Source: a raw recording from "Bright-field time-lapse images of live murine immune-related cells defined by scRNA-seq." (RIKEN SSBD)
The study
Single live mouse cells were filmed in bright field, then isolated by an automated cell picker and profiled by single-cell RNA sequencing, which gave each cell its type. One set covers three cell lines (T cell, leukemia, hematopoietic progenitor), the other primary blood CD4+ T, CD8+ T and B cells.

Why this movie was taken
It is one of many single-cell recordings pairing a cell's appearance over time with its sequencing-defined type. This cell was assigned to the T cell line; the three lines were imaged as a mixture (inferred from the file name). Nikon Ti2-E inverted microscope, 20x objective, transmitted light, one focal plane, no fluorescent marker; brightness is optical contrast and depends on focus. 30 frames, 1 min apart, 0 to 29 min. The field is a 32 x 32 µm crop, apparently re-centred on the cell in each frame, so travel across the dish cannot be read. Frames were enlarged 4x from 100 x 100 px (0.08 µm per pixel as shown) with one fixed contrast; none were dropped or averaged. No treatment is recorded; medium, temperature and substrate are unknown.

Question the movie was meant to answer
What do the shape, outline and internal texture of this cell look like over 29 min, and do they change?

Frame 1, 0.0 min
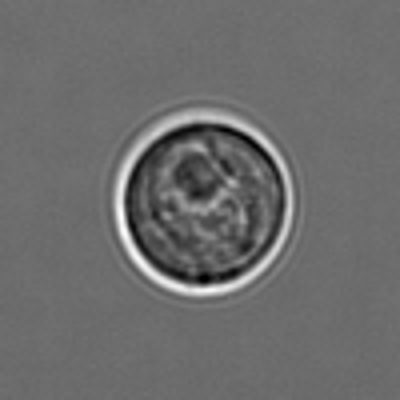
This is a single living mouse cell that sequencing later assigned to a T cell line. Lymphoid lines of this kind usually grow in suspension and divide continuously, with a large nucleus, prominent nucleoli and a thin cytoplasm holding mitochondria and vesicles. Beneath the plasma membrane, an actomyosin cortex under tension rounds up an unattached cell; local actin assembly or cortical weakening would instead produce protrusions or blebs. With no treatment recorded, the movie probes this baseline: whether the cell holds its shape and how its contents rearrange over 29 min.

At the start the cell is almost perfectly round, about 13 µm across, with no uropod, lamellipodium or bleb, so it is neither polarised nor visibly crawling. That is larger than a typical resting blood T cell (roughly 6–8 µm) and fits a growing line. Its sharp, continuous edge suggests an intact membrane. Inside, a compact body about 3–4 µm wide lies off-centre, bordered by a contrasting band; it may be a nucleolus, a nuclear lobe or a vacuole, and one unstained focal plane cannot decide. Around it, the coarse granular texture probably combines chromatin and organelles. I see no metaphase plate or cleavage furrow, though roundness alone does not establish cell-cycle stage.

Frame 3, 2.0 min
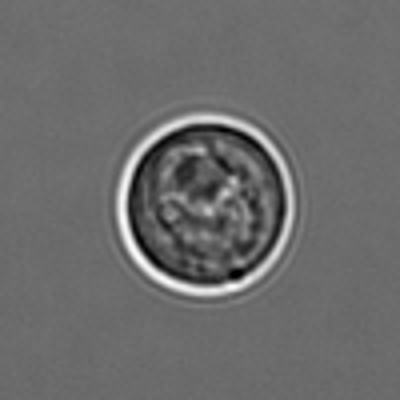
The cell keeps its rounded, unpolarised form while some of its contents shift, as expected if an evenly tensioned cortex encloses a living, mobile cytoplasm. Its diameter stays near 13 µm, and no protrusion or furrow appears.

The clearest mover is a small dense structure at the cell edge, which seems to slide about 2.4 µm along the margin, roughly 1.0 µm in the first minute and 1.3 µm in the second, always the same way. The off-centre body and the dark bar beside it barely shift, so the whole cell rotating rigidly cannot explain this. It may be a vesicle or granule dragged by cortical flow or moved in brief motor-driven runs, or a particle or small membrane fold on the outside; I cannot exclude a different granule entering focus.

The compact body stays in place, but its fairly even dark interior resolves into two dense patches with a paler middle. Its contents may be rearranging, but a slight tilt or focus change could look the same, so this does not yet identify it.

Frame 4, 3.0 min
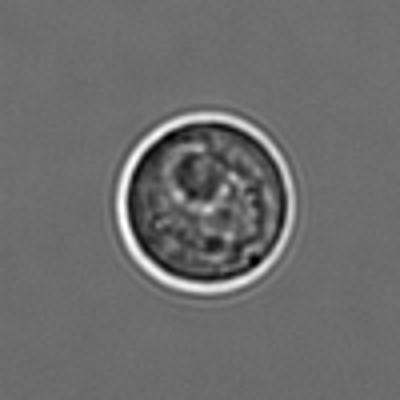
The cell keeps its rounded form, so the cortex still appears evenly tensioned while material beneath it moves. The dense structure at the margin travels another 1.8 µm or so along the edge, while the off-centre body stays nearly fixed, again arguing against rigid rotation of the whole cell. Such a pace suits slow cortical flow, or brief motor-driven runs averaged over a minute. Its close tracking of the edge favours something tethered to the cortex or stuck to the outer surface over a freely diffusing organelle.

The deeper cytoplasm also changes: a dense spot about 1.3 µm wide appears between the body and the margin, and the loop-like texture on the opposite flank breaks into smaller grains. These are probably organelles moving into and out of the focal plane. The compact body now shows a darker periphery around a paler middle instead of two patches, so that pattern was not stable. A vacuole or nucleolus remains possible, as does slight tilt or refocusing.

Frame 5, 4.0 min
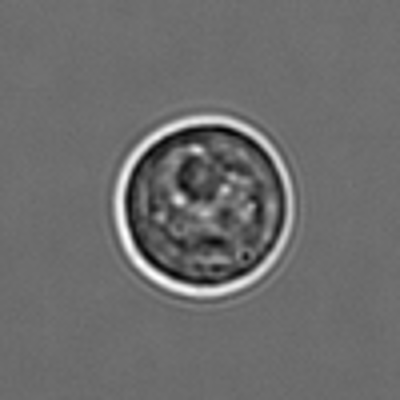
The cell keeps its round outline and diameter near 13 µm, so its cortex still appears evenly tensioned, while the structure that had been sliding along the margin leaves the edge. It now sits roughly 0.8 µm closer to the cell's centre, as a smaller dense dot with a pale surround. A granule or vesicle moving inward from the cortex would explain this, but so would something travelling over the curved upper or lower surface, which would also appear to move inward. This rules out a fixed fold at the rim and weakens my earlier point that tracking the edge favoured cortical or surface attachment over a free organelle.

Nearby, the dense spot broadens into a crescent about 2–3 µm wide, and two small dark spots appear near the margin, probably organelles regrouping or entering focus. The off-centre body holds its place, but its pale border breaks into separate bright points. These could be small vesicles or lipid droplets around it, or a slight focus change.

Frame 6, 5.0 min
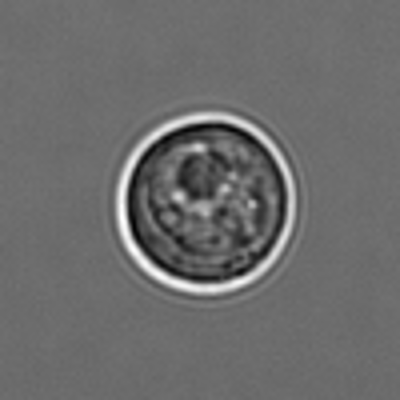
The cell stays round at about 13 µm, as an evenly tensioned cortex would keep it, and its contents continue to rearrange locally rather than turning as one mass. The pale points around the off-centre body keep nearly the same spacing, so they are probably persistent structures attached to or crowded against it, such as vesicles or lipid droplets, and a passing focus change becomes less likely. The body itself now has a dark arc on its far flank and looks about 4 µm wide, though this could be a neighbouring organelle coming into focus.

The margin is more mobile. The isolated granule gives way to a short chain of small dark spots beside the edge, so I can no longer identify it with confidence, and the dense crescent nearby shrinks to a small spot. Organelles dispersing or leaving the focal plane would explain both.

A smooth curved boundary now shows more clearly 1.5–2 µm inside the margin. It may be the edge of a large nucleus under thin cytoplasm, but a diffraction fringe parallel to the cell edge could look similar.

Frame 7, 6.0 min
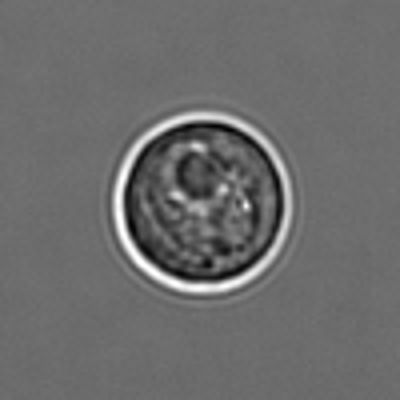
The cell stays round at about 13 µm, as an evenly tensioned cortex would keep it, while the cytoplasm between the off-centre body and one arc of the margin is reorganised. The chain of small spots by the edge gives way to a dense patch about 1.5 µm wide and a separate dark spot roughly 1.5 µm inside the margin. Organelles such as vesicles or mitochondria probably regrouped through motor transport and local flow, or entered the focal plane; one frame a minute is too sparse to trace individuals.

The off-centre body keeps its place, about 3.3 µm wide, and the pale points around it keep roughly their spacing, supporting a stable assembly. Its dark rim now encloses a more even interior, which fits a vacuole or nucleolus equally well.

The curved inner boundary breaks into grains along that same arc and persists mainly on one flank, where it is straighter than the cell edge. A simple edge fringe becomes less likely, but so patchy a line does not establish a nuclear envelope.

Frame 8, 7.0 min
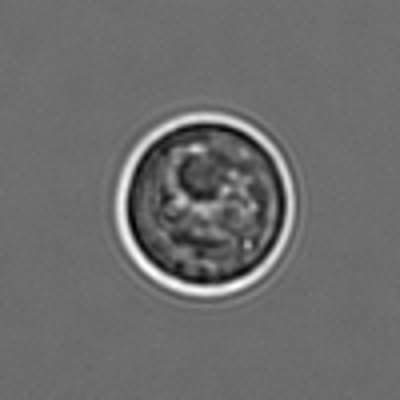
The cell stays round at about 13 µm, as an evenly tensioned cortex would keep it, while organelles in the half opposite the off-centre body regroup within a minute. The dense patch near the margin is gone, and a dense band about 4 µm long and 1 µm thick now lies deeper in the cytoplasm, with separate small spots between it and the edge. Mitochondria or vesicles lining up by motor transport could produce this, but so could an elongated structure tilting into the focal plane.

A compact bright granule also appears near the margin, roughly 3 µm from where the brightest one sat. A dimmer point remains at that earlier site, so this is probably a second granule rather than one that travelled.

The off-centre body and its neighbouring pale points hold their places, though its rim is now clear only around part of its circumference. The inner boundary fades on the flank where I had followed it, while a thin arc parallel to the edge shows on the other, which weakens the case for a nuclear envelope and makes an edge fringe plausible again.

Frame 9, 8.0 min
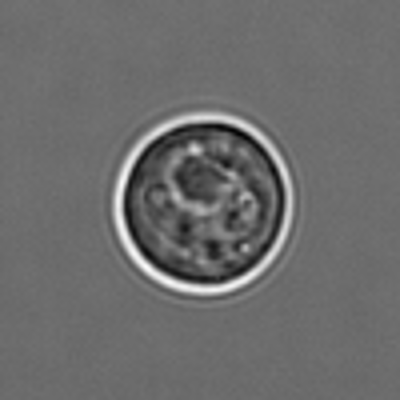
The cell stays round at about 13 µm, as an evenly tensioned cortex would keep it, while the off-centre body changes outline without leaving its place. It becomes angular, with a straight flank, but does not measurably enlarge. A nearly continuous pale border surrounds it, and three of the pale points in that border still stand within about 0.5 µm of where they stood a minute ago, which supports a stable assembly around the body. A free, tense, fluid-filled vacuole should stay round, so the corners slightly favour a nucleolus, a nuclear lobe or a soft compartment pressed by neighbouring organelles. A tilt or focus change could also alter this cross-section.

The dense 4 µm band seen a minute ago has given way to separate dark spots about 1 µm wide, probably because clustered organelles dispersed or left focus; it was not a lasting structure. A small ring appears nearer the margin, perhaps a vesicle displaced about 2 µm from the loop beside the body. The bright granule near the edge barely moves, so movement is uneven across the cytoplasm.

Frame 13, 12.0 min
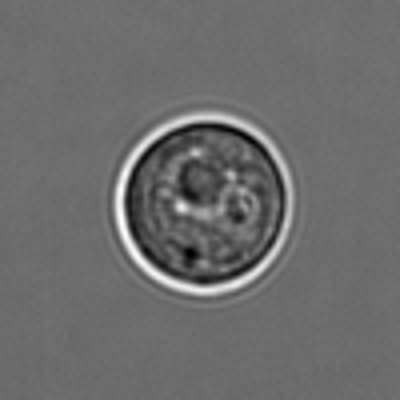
The cell's contents keep turning over within a stable round outline, still near 13 µm across, with no protrusion or furrow; the margin opposite the off-centre body flattens only faintly, by about 0.15 µm, at 10 min. The body loses its angular outline: it becomes narrow and poorly defined at 10–11 min, then is compact and round again, about 3.4 µm wide. The corners were therefore transient, and my earlier argument from them against a vacuole no longer holds.

Beside the body, a dense spot and pale granules remain within about 1 µm of their place throughout. A loop about 2.5 µm wide now surrounds them, possibly an endolysosome or an organelle cluster, though only its position has persisted.

Elsewhere, a broad dense patch near the margin gives way at 12 min to one dark spot about 1.2 µm wide, perhaps through clustering. The bright granule near the edge disappears at 10 min, returns near the same site, then disappears again, suggesting motion through the focal plane rather than lateral transport.

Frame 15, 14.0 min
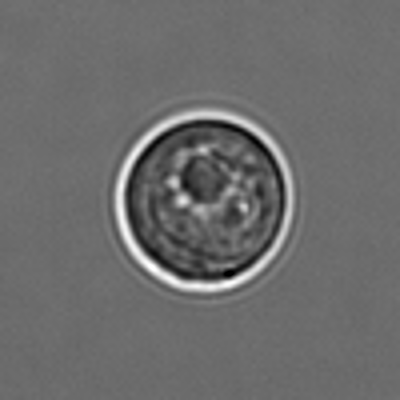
The cell stays mostly round, near 13 µm across, but the margin opposite the off-centre body shows a local departure from a smooth circle. At 14 min two straighter stretches meet there at a shallow corner, less than about 0.2 µm deep and no larger than the faint flattening of the same arc at 10 min. A local change in cortical tension or membrane attachment could produce it, as could a granule pressing on or optically distorting the edge. One frame is too little to call it a bleb, protrusion or furrow.

Beside that arc, a dense spot about 1 µm wide appears at the margin at 13 min and barely moves in the next minute. It coexists at 13 min with the older, deeper dark spot, which broadens and then vanishes, so it is not that spot having travelled outward. It may instead be a second granule entering focus at the cortex, or a particle on the outside.

The off-centre body keeps its place at about 3.5 µm, with two bright granules now against one flank, but the texture around it turns together by about 7° at 14 min. A small rocking of the cell, or of this body-side assembly alone, would do this. The neighbouring loop opens and loses definition, weakening the single-endolysosome reading in favour of a loose organelle cluster.

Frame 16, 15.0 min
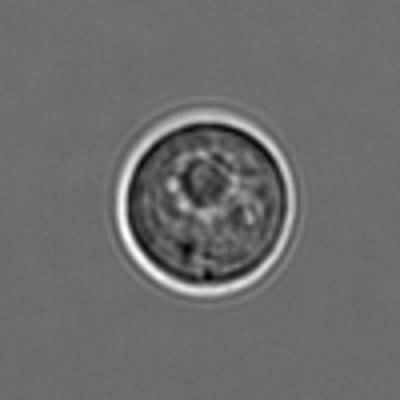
The cell restores its smooth round outline: the shallow corner seen at 14 min is gone, so it was a brief departure that a tensioned cortex could have pulled flat, or an optical distortion, and not the start of a bleb or furrow.

Beneath that arc, the dense spot at the margin now lies about 1.9 µm further along the edge, after barely moving in the minute before. If it is the same structure, it moves in starts and stops, as with motor-driven runs or intermittent attachment to cortical flow; a particle on the outer surface also remains possible. It now sits closer to where the corner was, yet the edge there is smooth, so its mere presence does not deform the margin.

The deeper dark spot, lost a minute ago, is back: a dense spot about 1 µm wide lies roughly 2.3 µm inside the margin, only about 0.6 µm from its 13 min site. The same granule or cluster probably left the focal plane and returned. The off-centre body holds its place, and the texture around it turns by only 3–4°, opposite in sense to the marginal spot's slide. The two therefore moved independently, and rigid whole-cell rotation does not explain the slide.

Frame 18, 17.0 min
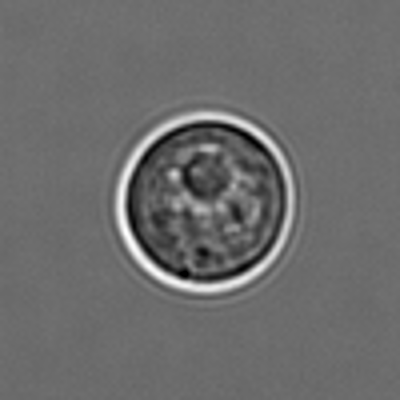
The cell stays smooth, round and near 13 µm across, while granules beneath its surface turn over too fast to trace at one frame a minute. The dense spot at the margin is absent at 16 min, and one appears at 17 min about 1.8 µm from the 15 min site, further along in the same direction as the last step. It may be the same granule passing through the focal plane, or another one, so my starts-and-stops reading of a single moving structure was too confident.

Deeper in, the dense spot also vanishes at 16 min, when one appears on a neighbouring flank about 3 µm away. By 17 min that is a diffuse patch, and a spot has formed about 1.4 µm from the original site. Motor transport, local flow or tumbling of organelle clusters could each produce this.

The off-centre body stays put and regains a rounder outline, with pale granules still crowded around it, though the texture around it turns together by about 8° at 17 min, after a few degrees the other way since 14 min. This small rocking could carry the margin along by about 0.8 µm, so only part of the marginal shift needs transport. The contrast in mobility still supports a stable compartment among mobile organelles, with a vacuole and a nucleolus equally possible. The edge is smooth beside the marginal spot again, so such spots do not consistently deform it.

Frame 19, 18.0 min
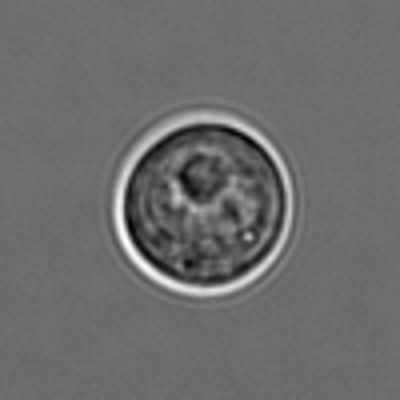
The cell stays round, near 13 µm across, as an evenly tensioned cortex would keep it, while small granules beneath its surface change place or depth within a minute. The marginal dark spot and the deeper one seen at 17 min give way to a single spot lying between their two sites, roughly 1 µm inside the edge. Either could have moved there, or the two could have met; one frame a minute cannot separate these.

On a neighbouring flank, a compact bright granule with a dark surround appears about 2 µm inside the margin, probably a refractile vesicle or lipid droplet that rose into focus or moved from a pale patch about 1.5 µm away.

The off-centre body stays put, while the pale points around it soften into a more continuous band. The edge halo also becomes uneven, so slight tilt or refocusing may contribute. Several nested arcs now parallel one flank, which favours diffraction fringes over a nuclear envelope for the inner boundary I followed earlier.

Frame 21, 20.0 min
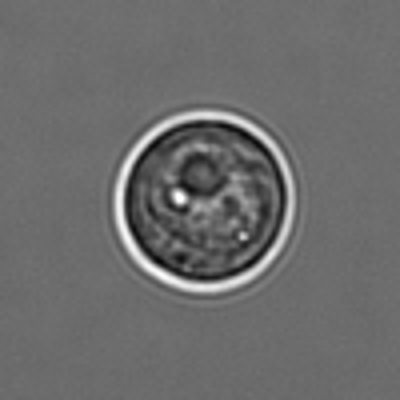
The cell stays round, near 13 µm across, as an evenly tensioned cortex would keep it, while one strongly refractile structure becomes prominent against the off-centre body. At 19 min a pale, elongated band hugs that flank; a minute later a single bright granule about 1.3 µm wide, with a dark surround, stands there. A lipid droplet or vesicle probably moved into focus or compacted in place, since that site was already pale. A droplet could act as a small lens, so this brightening need not mean new material. The edge halo also evens out, so refocusing may contribute.

The smaller granule near the margin stays within roughly 0.7 µm of its place, so its neighbourhood is comparatively quiet. The marginal dark spot is lost at 19 min, and one reappears about 0.9 µm away at 20 min.

The off-centre body broadens and turns angular at 19 min, then regains a round rim around an even interior. Its corners are again transient, leaving vacuole and nucleolus both open.

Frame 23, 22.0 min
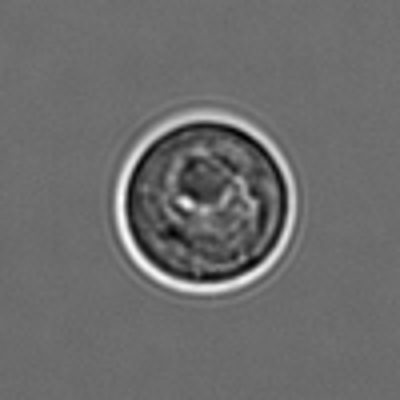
The cell stays round at about 13 µm, as an evenly tensioned cortex would keep it, while its small granules go on shifting and the crowd around the off-centre body is reshaped. The bright granule against the body dims and stretches to roughly 1.5 µm along that flank by 21 min, then stays there. It has probably tilted, spread or left best focus; 20 min may simply have caught it at its most lens-like.

The smaller bright granule, lately quiet, fades and lies about 1.1 µm away at 21 min, mostly along the margin and only slightly closer to it; a faint point remains nearer the edge at 22 min. Its small shifts at 19–20 min went the same way round, so a short transport run or local flow fits, but so does another granule entering focus.

On the body's opposite flank, scattered pale points give way to a kinked band about 3 µm long beside a dense crescent. It could be an elongated organelle, a chain of vesicles or a nuclear fold. The body again turns angular without moving far. The edge halo also softens on the side nearest the body, so tilt or focus may contribute to these changes.

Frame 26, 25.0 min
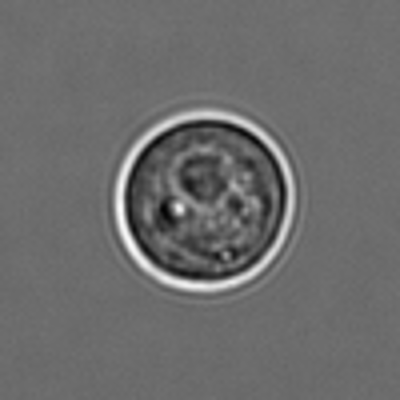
The cell stays round at about 13 µm, as an evenly tensioned cortex would keep it, and one small granule moves steadily enough to follow. A faint point at the margin opposite the off-centre body becomes a sharp bright granule at 23 min, then slips about 0.5 µm each minute along the edge and slightly inward, gaining dark flanks. This continues the direction of the bright granule seen since 18 min; if it is the same one, it has gone about 2.5 µm round the margin in 7 min. Such persistence fits slow cortical flow or short motor-driven runs, though a particle on the outer surface is not excluded.

The granule against the body dims at 23 min and becomes bright and compact again at 24 min, supporting repeated tilting or passage through focus. By 25 min it lies about 0.7 µm away, beside a dense crescent. A nearby dark spot, nearly still until then, may have moved about 1.5 µm to join it, or the granule's own dark surround deepened.

The kinked band dissolves into points by 23 min, weakening my suggestion of a nuclear fold; a dense spot there then stays put for three frames. The body regains a rounder outline.

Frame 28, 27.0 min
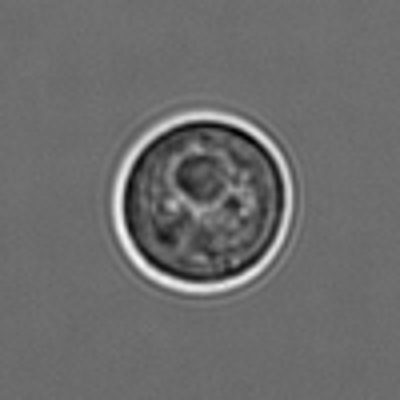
The cell stays round at about 13 µm, as an evenly tensioned cortex would keep it, while dense material next to the off-centre body travels through the cytoplasm. The dark spot that had met the bright granule moves about 1 µm in each of the two minutes, first mainly around the flank and then outward toward the margin, and softens. The granule dims but shifts only 0.2–0.4 µm per minute. Their separation makes a distinct organelle or cluster more likely than the granule's own dark surround, one of my two readings at 25 min. Motor transport with a change of direction would fit, as would local flow or an object tilting through focus.

The small granule near the margin brightens and moves about 0.3 µm outward at 26 min, then only a faint point remains, about 0.9 µm back along the edge. If it is the same granule, its drift around the margin has reversed, weakening the case for steady cortical flow.

The off-centre body stays anchored and regains a clearer pale border, while the dark spot on its opposite flank barely moves, so the movement is local.

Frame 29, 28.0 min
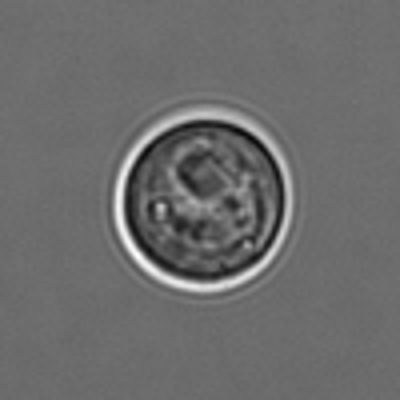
The cell stays round at about 13 µm, as an evenly tensioned cortex would keep it, while granules that were dim a minute ago become sharply refractile and the outward run of dense material ends. The dark spot is gone from its last site; the nearest similar spot lies about 1.5 µm back toward the cell's interior. It either reversed or left focus while another appeared, so my transport reading at 27 min is weaker. The granule beside it, nearly still before, moves about 1 µm outward and regains a dark surround.

Near the margin, a bright granule appears about 1.5 µm from the last faint point, again back the way the earlier granule had come, perhaps the same one on a return run. A dense arc about 3.5 µm long also appears parallel to that margin, possibly an elongated organelle or a fold.

The off-centre body turns angular again in place, with a straight pale line along one flank. The edge halo softens on its side, so tilt or focus may contribute. The dark spot close to the body barely moves and the surrounding texture turns by only about 5°, so any whole-cell rotation is small.

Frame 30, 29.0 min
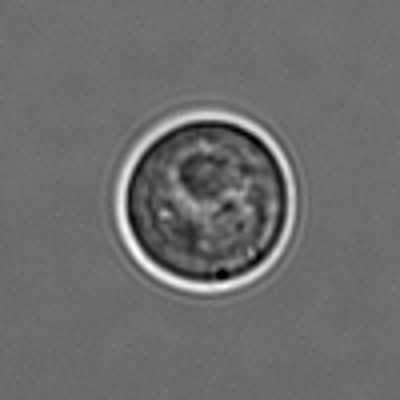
The cell ends the recording as round and unpolarised as it began, about 13 µm across, as a tensioned cortex would keep it, while its contents kept rearranging over 29 min. The clearest new feature is a very dense spot about 1 µm wide at the margin opposite the off-centre body, where only a faint notch showed a minute ago. A granule probably came into focus against the cortex, or a particle on the outer surface did; the outline stays smooth there, so this is not a bleb.

The nearby bright granule shifts about 0.6 µm outward, while the one on the other flank dims and moves about 0.4 µm sideways at an unchanged depth, so they share no common flow. Two dark patches between them blur into one, through clustering or defocus. The dense arc persists, though more broken, which favours a real structure over a momentary fringe.

The off-centre body stays anchored but loses its corners and straight pale line. Across the recording such corners have come and gone without any consistent link to the edge halo, so this focus cue does not account for them; a slight turn or pressure from neighbouring organelles remains possible. Its identity, vacuole or nucleolus, remains unresolved.

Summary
The cell behaved as a round, unattached-looking lymphoid cell whose shape stayed stable while its contents kept rearranging. A tensioned actomyosin cortex probably maintained the form, though cortical tension was not measured; in other T cells, lowering cortical tension brings on blebbing [PMC7028084], and none appeared here. The diameter stayed between 12.9 and 13.0 µm from 0 to 29 min, with no uropod, sustained protrusion or furrow. Departures from a circle never exceeded about 0.2 µm; the clearest were a faint flattening at 10 min and a shallow corner at 14 min, both opposite the off-centre body and both gone a minute or two later.

Inside, one off-centre body about 3.5–4 µm wide kept its place throughout, although its outline turned angular at 8, 19, 22 and 28 min and rounded again between. The texture beside the body was nearly fixed, while the half opposite it was largely replaced within a few minutes. Granules there appeared, shifted by about 0.5–2 µm per minute or vanished. One bright granule, if a single object, crept about 3 µm round the margin from 18 to 26 min and then turned back. Motor transport, local flow and passage through the focal plane remain possible. The body-side texture rocked by up to about 8° (notably at 14 and 17 min), but granules moved further and in different directions, so rigid whole-cell rotation cannot explain the changes.

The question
The movie answers this partly. Shape and outline are clear: the cell stays round, smooth-edged and near 13 µm across. Internal texture is granular and changes nearly every minute, chiefly in the half opposite a persistent off-centre body. What those structures are is not answered. One unstained focal plane cannot separate vacuole, nucleolus or nuclear lobe, and the edge halo changes at times, so focus or tilt may contribute. Crawling cannot be judged because the crop follows the cell. One cell cannot show what is typical of its type, and three other cells of this line filmed the same way were far less regular, with outlines departing from a circle about five to ten times more.

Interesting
First, the cell is divided in mobility though not in shape. Around the body, successive frames match closely (correlation about 0.8, and up to about 0.7 after 10 min); in the opposite half the match is about 0.3 and is lost within a few minutes. The three other T-line cells showed no comparable quiet sector. The body could be a nucleolus, nuclear lobe or vacuole, with a nucleus or a packed organelle cluster holding its surroundings still and freer cytoplasm opposite. I am confident of the contrast, but unsure what the body is. DNA and nucleolar dyes plus an endolysosomal dye, with z-stacks, would identify it.

Second, a dense spot recurs at the margin opposite the body (0–3, 13–15, 17 and 29 min). This could mark an internal polarity without a polarised shape, a favoured docking site, or a particle on the outer surface. Recurrence is clear, but being the same object is doubtful. It slid one way round the margin at 0–3 min and the other way at 14–17 min, which argues against one steady cortical flow. Membrane and centrosome labels, faster 3D imaging and gentle washing would separate these.

Third, pale granules gather around the body at much the same sites throughout and repeatedly brighten in place, notably near 4, 12–14 and 20–24 min. They could be lipid droplets or vesicles held nearby. I am moderately sure of the clustering and much less sure of their nature, since focus alters brightness. Lipid and lysosome dyes would test identity, and microtubule disruption would test whether transport keeps them there.

Fourth, this cell's unusual roundness among its line could reflect a cell-cycle stage, a stiffer cortex, weak attachment or poor health; the movie cannot choose. A DNA stain and a viability dye would.

